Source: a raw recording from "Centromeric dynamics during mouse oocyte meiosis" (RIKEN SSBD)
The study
Confocal time-lapses of mouse oocytes in meiosis, on SUMO, PIAS ligases (which promote SUMO attachment), Sgo2 and PP2A at centromeres, and on centromeric cohesion.

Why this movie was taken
It is one of several recordings of oocytes expressing mNeonGreen-PIAS(dn)-Rec8f-CENP-C, a dominant-negative PIAS tethered to kinetochores through CENP-C and, by its name, a cleavable Rec8 fragment. Rec8 is a meiotic cohesin subunit that separase can cut. A parallel set carries a non-cleavable fragment, Rec8f(nc), presumably for comparison. Left panel: fluorescence, maximum projection of 10 planes 2.6 µm apart; green is mNeonGreen on the fusion, magenta is H2B-mCherry (chromosomes). Right panel: transmitted light, middle plane only. Field 30 µm, 0.119 µm per pixel; 145 frames about 5.58 min apart, 0 to 803.2 min. The stage at the first frame is not recorded and no treatment times are given. Jumps of the whole field are probably microscope re-centring. Images are smoothed, gamma 0.8, with one fixed contrast per channel for this movie alone, so a weak channel can show mostly background; bleaching is uncorrected. One frame is missing and black. Depth is lost in the projection.

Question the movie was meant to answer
Where and when is the green fusion seen relative to the chromosomes, and how do the chromosomes behave over the recording?

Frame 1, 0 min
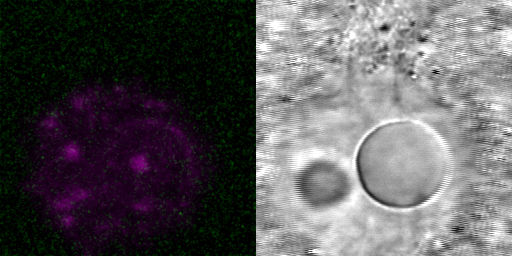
This is a fully formed but still prophase-arrested mouse oocyte, its homologous chromosomes paired as bivalents inside an intact germinal vesicle. H2B-mCherry fills a rounded nucleus about 21-24 µm across, and transmitted light shows a smooth nucleolus about 11 µm wide with a smaller, darker round body about 6 µm wide beside it, probably a second nucleolus. The chromatin is still decondensed: H2B is faint and diffuse, with brighter clumps that are probably pericentromeric heterochromatin, and a thin arc follows part of the large nucleolus's edge.

When meiosis resumes, Cdk1 activity normally dissolves the nucleolus and envelope, chromosomes condense, and a spindle gathers the bivalents. At anaphase I separase cuts Rec8 along the arms, while Sgo2-PP2A keeps centromeric Rec8 uncut so that sister chromatids stay together until meiosis II. The fusion places dominant-negative PIAS at kinetochores to test whether local SUMO attachment supports that centromeric cohesion. The Rec8 fragment probably lets separase release the PIAS part, which would limit the interference to the time before cleavage.

No centromeric foci of the mNeonGreen fusion are detectable. Its channel is very weak but not uniform: averaged over areas, the cytoplasm is about three times brighter than the nuclear interior. The fusion is therefore probably cytoplasmic and kept out of the nucleus, though cytoplasmic autofluorescence would look similar.

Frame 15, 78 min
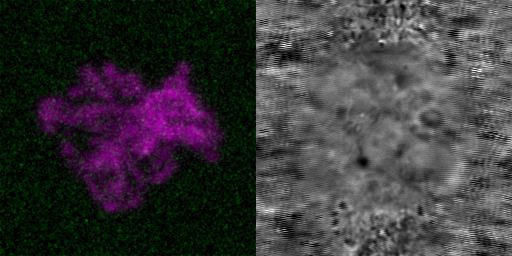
The oocyte has resumed meiosis and undergone germinal vesicle breakdown. For about 40 min the nucleus changed little. From about 50 min the chromatin began to clump, and by 67 min H2B-mCherry was brighter and had drawn into an irregular mass, pulling back from parts of a nuclear boundary that was still sharp. Condensation therefore began before breakdown. At 73 min both nucleoli were still present, the larger with a fading rim; by 78 min both had gone, leaving only small remnants, and the boundary had lost its crisp outline. Their loss together supports the smaller body being a nucleolus.

Rising Cdk1 activity probably drives this: condensin-based compaction, then phosphorylation of nucleolar proteins, lamins and pores. H2B now forms thick, tangled strands with one denser side; individual bivalents are not resolved. Compaction explains the brighter H2B, though continued H2B expression may add to it.

The weak mNeonGreen signal, lower in the nucleus through 73 min, is level across the former nuclear area by 78 min. Granules still stay out of that area, so the signal that entered is probably soluble protein, most simply the fusion, rather than organelle autofluorescence. It shows no centromeric foci yet.

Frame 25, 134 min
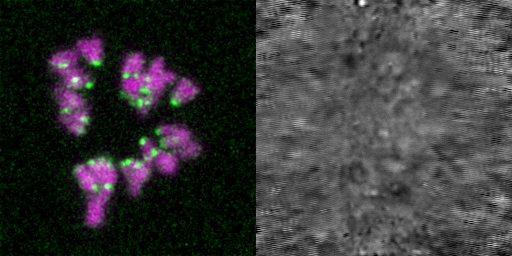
With the nuclear envelope gone, the PIAS(dn) fusion has loaded onto centromeres and the bivalents have separated into compact bodies. mNeonGreen foci first appear at 84 min, within about 6 min of breakdown, dim and on still-stringy chromatin; they roughly double in brightness by 89 min, many in pairs, and brighten a little more to about 100 min before levelling off. Since the weak mNeonGreen signal was lower inside the nucleus until the envelope opened, nuclear exclusion followed by rapid binding is the simplest explanation. Stronger CENP-C binding as Cdk1 activity rises could add to it; that is not tested here.

Compaction continued more slowly. The chromatin thread enclosing a gap broke up between 95 and 117 min, and the mass resolved into several groups of short, thick bivalents, although projection still prevents counting all 20.

From 117 min these groups surround an open centre, many with centromeres facing inward and arms outward. In mouse oocytes, a growing microtubule ball places bivalents on its surface this way before the spindle becomes bipolar. That is probably happening here, with microtubules unlabelled. Meanwhile the granule-poor area becomes indistinct as cytoplasm apparently mixes in.

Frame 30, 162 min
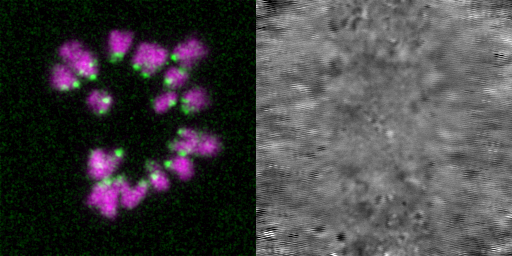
The bivalents have largely separated into a ring, probably the prometaphase belt known from mouse oocytes, where chromosomes circle the forming spindle before biorientation. The crowded clusters loosen progressively: a small bivalent leaves one cluster by 145 min, and the clump nearest the centre opens into separate bodies between about 145 and 156 min. The middle stays empty even in projection. Bivalents spread over a whole ball should cover it, so this favours a ring viewed roughly along its axis over the ball-surface arrangement suggested earlier.

The PIAS(dn) fusion stays on centromeres, most of which now face inward with chromosome arms outward. Probably kinetochores contact central microtubules while chromokinesins push the arms away, although neither is labelled.

Several bivalents carry two foci near the same inner end, plausibly the two homologs' centromeres. They show no clear stretching between opposite poles, but tension along the viewing axis would be hidden. Fusion brightness shows no consistent change.

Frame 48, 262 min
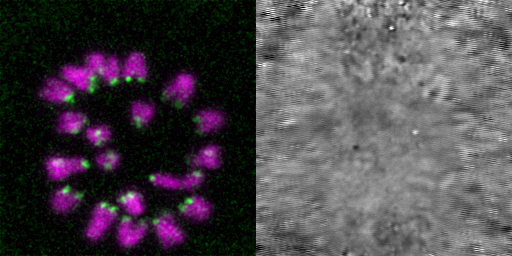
The oocyte is still in prometaphase about three hours after envelope breakdown, its bivalents spread out but not aligned on a plate. The clusters loosen steadily, and by 262 min roughly 20 bodies can be made out, close to the 20 bivalents expected.

The centre does not stay empty. One small bivalent leaves the ring's inner edge, lies over the middle by 229 min and then crosses to the opposite side; others also lie inside the outline. Their centromeres often overlie the chromatin, as if seen end-on, while peripheral centromeres still face inward. This weakens the earlier ring reading and again favours bivalents moving over a rounded, probably microtubule-filled, spindle.

From about 212 min one bivalent stretches, with foci near opposite ends about 5 µm apart by 262 min, perhaps from opposing pulls. Most keep their foci together, so biorientation is not general.

PIAS(dn) remains centromeric and homologs stay joined, as expected before separase activation. Many foci look somewhat dimmer, but bleaching or depth could explain this.

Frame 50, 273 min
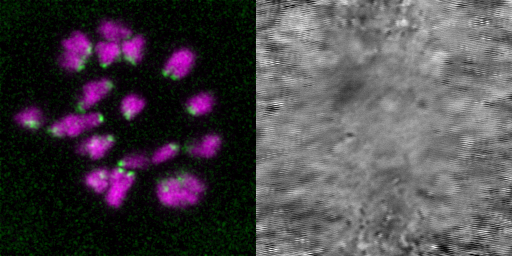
Bipolar pulling now appears to reach more than one bivalent, which suggests the spindle is gaining two opposing poles. At 268 min, one bivalent at the edge of the group still looked compact on one side. By 273 min it and its neighbour are elongated, with PIAS(dn) foci at opposite ends, about 4.5 and 5.5 µm apart. The first stretched bivalent lengthens further, its foci parting from about 5 to 6.5 µm as the chromatin between them thins. Homolog separation seems unlikely this early and in isolation; a chiasma under tension is more plausible, although two overlapping neighbours could look similar in projection.

The three stretch axes are roughly parallel, as expected if a common spindle axis is emerging. Many other bivalents keep both foci on one side, and one now lies well outside the group, so this is rearrangement without a metaphase plate. The extended chromosomes still carry centromeric fusion, with no sign of general cohesion loss.

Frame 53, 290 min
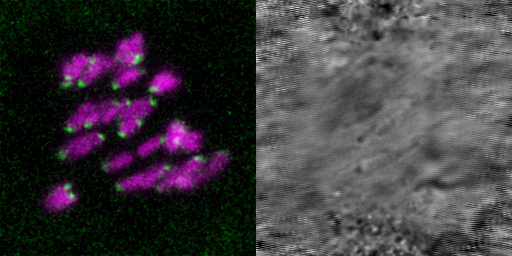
The spindle has now probably become bipolar around most of the bivalents. Between 279 and 284 min the chromosomes quickly come into line, and by 290 min many are elongated along one shared direction with PIAS(dn) foci at opposite ends, up to about 6 µm apart on the clearest. Fine transmitted-light striations run the same way, most plainly from 284 min, in a granule-poor zone; they are plausibly microtubule bundles, so the axis no longer rests on chromosome stretching alone. Homologous kinetochores are probably gaining attachments to opposite poles, while chiasmata, held by arm cohesin, resist the pull.

Congression lags behind: bivalents remain scattered about 18 µm along this axis, so there is no plate. One outlying bivalent keeps both foci facing the group, suggesting it is not yet bioriented.

Two aligned bodies with outer foci about 7 µm apart show little chromatin between them. They could be an extremely stretched bivalent, separated homologs or unrelated neighbours; projection cannot decide. The fusion otherwise remains centromeric, without general homolog separation.

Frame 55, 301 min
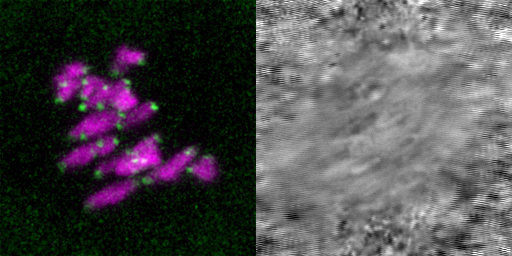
Congression has begun: the roughly bipolar spindle is now collecting the bivalents toward its middle, into a loose, uneven band across the stretch axis. Their centres spread about 18 µm along this axis at 290 min but only about 13 µm by 301 min, when one compact bivalent still lies at the trailing end. The isolated bivalent at one side moves several micrometres inward by 296 min, and one on the opposite side has also joined the group by 301 min. Before they moved in, both had their PIAS(dn) foci facing the group, so kinetochores were probably leading. Motor-driven sliding along microtubules, perhaps by CENP-E, could do this before biorientation; reorientation with opposing pulls would then centre them.

Many bivalents remain elongated along the transmitted-light striations, with foci at opposite ends, but a few at the margins stay compact or tilted, so this is late prometaphase rather than a metaphase plate. Chromatin now overlaps the doubtful widely separated pair, leaving it unresolved. The fusion remains centromeric, and the chromosomes converge instead of segregating, arguing against anaphase.

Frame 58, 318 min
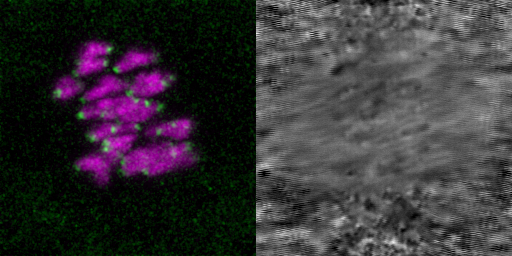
Congression continues but is slowing: the bivalents form a more uniform array on the roughly bipolar spindle, without yet making a plate. The chromosome group shortens along the spindle axis from about 17.5 µm at 301 min to 15 µm by 312 min, partly because the compact bivalent at one end is taken in, and then stays at 15 µm. The stretched bivalents and the fine transmitted-light striations keep nearly the same direction; any shared turn is only about 5°, within the wobble between frames, so the axis is stable while chromosomes move along it.

Many bivalents lie parallel, with PIAS(dn) foci at opposite ends, as expected if chiasmata are resisting opposing pulls. They form two staggered groups, with a gap most obvious at 312 min, so this is still prometaphase, probably with bivalents oscillating and correcting attachments.

A different compact bivalent now lies just outside the opposite margin. Its visible focus faces inward at 307-312 min but outward by 318 min, suggesting reorientation, though with planes 2.6 µm apart a second focus could be missed. The fusion remains centromeric, with no directed homolog separation.

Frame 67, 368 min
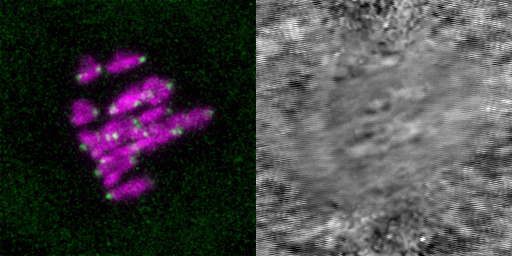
Alignment is fluctuating rather than stalled: most bivalents stay under opposing pulls, but stray ones leave and rejoin, so this is late prometaphase without a metaphase plate. The chromosome group is about 18 µm long along the spindle axis at 324-329 min, shrinks to about 13-14 µm by 335-340 min as strays return, then lengthens again to about 16 µm by 368 min. The bivalents tilt back by about 8° near 335 min, while the striations hold their direction, so this looks like chromosome rearrangement more than a spindle turn.

One compact body lies about 4 µm outside the group toward one pole at 324 min and is gone from there by 335 min. It probably returned, although movement in depth is possible. The marginal bivalent moves roughly 3 µm inward between 335 and 346 min, then stays at the edge. Its PIAS(dn) foci, two at 335 min, keep facing the group, so the outward focus at 318 min marked no lasting reorientation. Another bivalent extends toward the opposite pole from 357 min. Such excursions fit attachment correction, probably involving Aurora B/C.

The fusion remains centromeric, and there is no general homolog separation.

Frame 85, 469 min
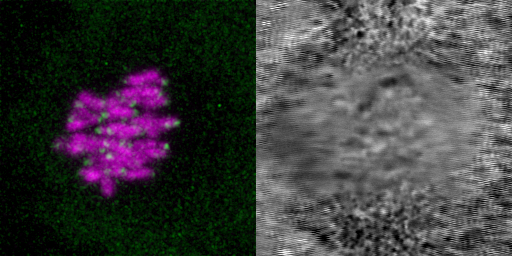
The spindle has gathered its stray bivalents into one group and has turned, but there is still no tight metaphase plate. The gathering is mainly sideways: the group narrows across the spindle from about 18 to 15 µm, while its length along the axis fluctuates between about 14 and 17 µm and ends near 15 µm. A tilted bivalent pair on one side, well apart at 402 min, swings parallel to its neighbours and joins by 435 min. On the opposite side, the compact bodies merge with the edge by 418-435 min. The separated elongated bivalent at the margin shows PIAS(dn) foci at both ends by 385 min, so it was probably already bioriented, and closes up by 452-469 min.

Bivalents and striations turn together by roughly 20-25° between about 379 and 457 min, as one spindle or with the whole cell. Many foci lie inside the staggered chromatin. In mouse oocytes, stable kinetochore attachments develop over hours, so slow alignment need not be abnormal.

Diffuse fluorescence fades beyond one pole from about 435 min, possibly the oocyte edge as the spindle nears the cortex, though re-centring prevents measuring migration. Centromeric fusion persists, without homolog separation.

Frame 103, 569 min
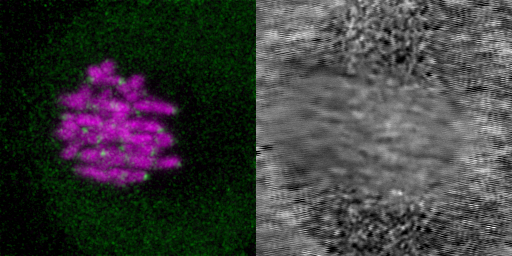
The oocyte is holding its bivalents under opposing pulls without keeping them in a plate, and anaphase I has not begun about eight hours after envelope breakdown. In other work anaphase and polar body extrusion follow 7-9 h after breakdown [PMC6168559], so this is late within the usual range. The group tightens to about 12 µm along the spindle axis at 524 min, but loosens to 15-16 µm by 535-569 min. Elongated bivalents remain parallel to the transmitted-light striations, and several clearly end in PIAS(dn) foci.

Alignment is dynamic. At 502 min one bivalent projects about 4-5 µm beyond the group toward a pole, its outer PIAS(dn) focus at the tip; by 508 min it has largely withdrawn and by 513 min it is back, with smaller projections on that side at 519 and 535 min. This suggests brief kinetochore-led pulling, then recentring, rather than homolog separation. Neighbours at the spindle's flank also rearrange, and a compact two-lobed body stands out there from about 547 min.

Arm cohesion is therefore probably intact and separase inactive. Foci are dimmer than at 469 min but have no sudden drop, so bleaching, depth or gradual fusion loss could explain this. Transmitted light shows no clear membrane where diffuse fluorescence fades, so the earlier cortex interpretation remains unconfirmed.

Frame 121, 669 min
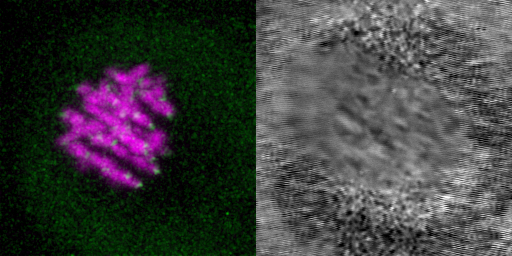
The oocyte is still holding its homologs together under opposing pulls, and anaphase I has not begun almost ten hours after envelope breakdown, beyond the 7-9 h reported for anaphase and polar body extrusion in other mouse oocytes [PMC6168559]. The main event is a spindle turn: bivalents and transmitted-light striations begin to rotate together after about 575 min, make roughly half of the turn by 591 min, stay near that angle until about 641 min, then turn further to a total of roughly 25-30° by 669 min. The region where diffuse fluorescence fades shows no clear matching turn. If it is the oocyte edge, the spindle probably swung inside the cell, perhaps driven by actin, but this remains tentative.

Alignment keeps fluctuating. At 597-608 min one bivalent projects a few micrometres toward a pole; by 619 min it is back beside its neighbours. The group spans about 14 µm along the axis, only slightly less than before, so no tight plate has formed.

PIAS(dn) foci still mark centromeres, some at outward-facing bivalent tips. Their persistence fits uncleaved Rec8 fragment and inactive separase, though the spindle checkpoint is not reported.

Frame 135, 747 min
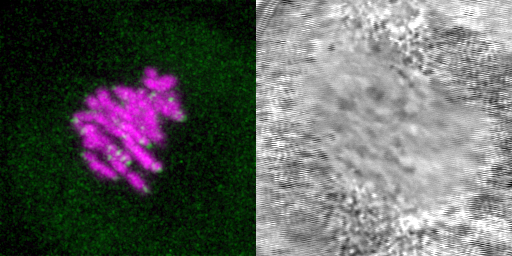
The oocyte is still in metaphase-like arrest or delay: opposing pulls persist, but homologs do not separate into two sets about 11 hours after envelope breakdown. The chromosome group still spans about 13 µm along the spindle axis. The elongated bivalents rock rather than turn steadily: they tilt on by about 10° to 686 min, fall back by 731 min, and by 747 min lie only about 8° beyond their direction at 669 min. The striations show no clear net turn, so the spindle axis has largely settled.

Alignment becomes less even at one flank. From 697 min a notch opens there, and by 720 min a few bivalents stand apart. One is V-shaped, with arms outward and its visible PIAS(dn) foci toward the group, suggesting incomplete biorientation. Such a chromosome could help keep the spindle checkpoint active; in oocyte halves a single bivalent suffices [PMC3220673], but neither checkpoint nor APC/C is reported here.

Fusion foci persist at outward tips, with no general centromeric loss. A cluster of foci within the chromatin at 747 min could be overlapping bivalents and is not evidence of sister separation.

A faint transmitted-light arc beyond the dim region from 736 min, possibly the oocyte membrane, modestly supports the earlier cortex interpretation.

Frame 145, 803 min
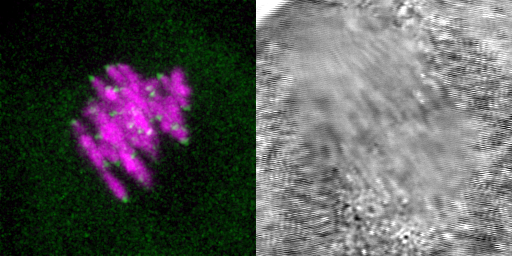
The oocyte ends the recording still in meiosis I, about 12 hours after envelope breakdown, with homologs pulled toward opposite poles but not separated into two sets. Bivalents and transmitted-light striations turn by roughly another 10-15°, and PIAS(dn) foci sit at more of the pole-facing tips on both sides, clearest from 786 min, consistent with sustained opposing tension.

The V-shaped bivalent at the flank becomes more elongated along the axis by 803 min, perhaps nearing biorientation. At the other flank, two staggered bodies line up end to end from 792 min in a chain about 11 µm long; they were separate before, so neighbouring bivalents fit better than one splitting.

Smooth medium beyond the arc now confirms it as the oocyte edge, toward which one spindle end points; much of the dim region lies inside it, correcting the earlier equation of dimming with the edge.

Centromeric fusion and joined homologs suggest separase stays inactive. Three sister oocytes recorded with the same fusion entered anaphase I about 7-8 h after breakdown, so the fusion does not generally block it. The failure is particular to this oocyte; incomplete attachment, its own expression level or its health remain possible.

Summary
The oocyte left prophase arrest and stayed in meiosis I to the end. Chromatin condensed from about 50 min; nucleoli and nuclear boundary were lost between 73 and 78 min, probably through rising Cdk1 activity. The weak mNeonGreen signal was lower in the nucleus until then, levelled at 78 min, and PIAS(dn) foci marked centromeres from 84 min. Bivalents resolved and spread around a probable microtubule-filled centre, many with centromeres inward (117-262 min). Isolated bivalents stretched from about 212 min. At 279-290 min many aligned together, parallel to transmitted-light striations, with foci at opposite ends, so the spindle had probably become bipolar, about 3.5 h after breakdown. Congression then shortened the chromosome group from about 22 to 15 µm along the axis by 312 min. Afterwards its length fluctuated between about 12 and 18 µm while strays joined sideways, and it never kept a tight plate. Single bivalents made brief excursions and returned, probably during attachment correction. The spindle axis turned, mainly at about 379-457, 575-669 and after 747 min, and by 803 min one end pointed toward the oocyte edge. Chiasmata, held by arm cohesin, presumably resisted the opposing pulls: homologs never separated into two sets in about 12 hours after envelope breakdown.

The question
Partly answered. The fusion makes no foci at 0-78 min, when its weak signal is mostly outside the nucleus. It appears as centromeric foci at 84 min, brightens to about 100 min and persists to 803 min: inward-facing at 262 min, at opposite bivalent ends at 301 min, and at several pole-facing tips at 803 min. Foci fade gradually to under half their peak brightness by about 570 min and then hold or recover slightly; uncorrected bleaching and depth prevent reading this as loss. There is no sudden drop, whereas in three sister oocytes with the same fusion the foci dim abruptly as homologs separate, consistent with separase release. Chromosome behaviour is clear from condensation to prolonged, imperfect alignment. Without anaphase I, this movie cannot show release of PIAS(dn) or its effect on sister centromere cohesion in meiosis II. Because those sisters entered anaphase I about 7-8 h after breakdown, PIAS(dn) alone does not explain the block here, although expression cannot be compared between movies.

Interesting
1. The fusion became visible at centromeres within about 6 min of envelope breakdown, just after its weak signal spread into the former nucleus. Nuclear exclusion is the likely explanation, with Cdk1-enhanced CENP-C binding possible as well; the timing is certain, the mechanism less so. Test CENP-C mutants, and a version carrying a nuclear localisation signal, before breakdown.

2. Homologs stayed joined for about 12 hours, longer than the 7-9 h reported before anaphase and polar body extrusion in cultured mouse oocytes [PMC6168559] and than in the three sister oocytes (about 6.9, 7.3 and 7.9 h); one with the non-cleavable fusion took about 7 h. Persistent checkpoint signalling from poorly attached bivalents, unusually high expression, or phototoxicity in this oocyte could explain it. The delay is clear, its cause unknown. Compare raw fusion levels between oocytes, image securin or cyclin B1, and inhibit Mps1.

3. Diffuse mNeonGreen-channel signal lies outside the nucleus before breakdown, is lowest at about 200 min, and rises roughly two- to threefold outside the spindle region by 569 and 803 min. It could be unbound fusion accumulating as translation continues, largely excluded from the spindle, or autofluorescence. Its levelling at breakdown, while granules stayed outside, favours soluble fusion early on; confidence in the later rise is low, because focus and position changed. Image uninjected oocytes, quantify raw planes, and compare Rec8f with Rec8f(nc); blotting would detect cleavage.

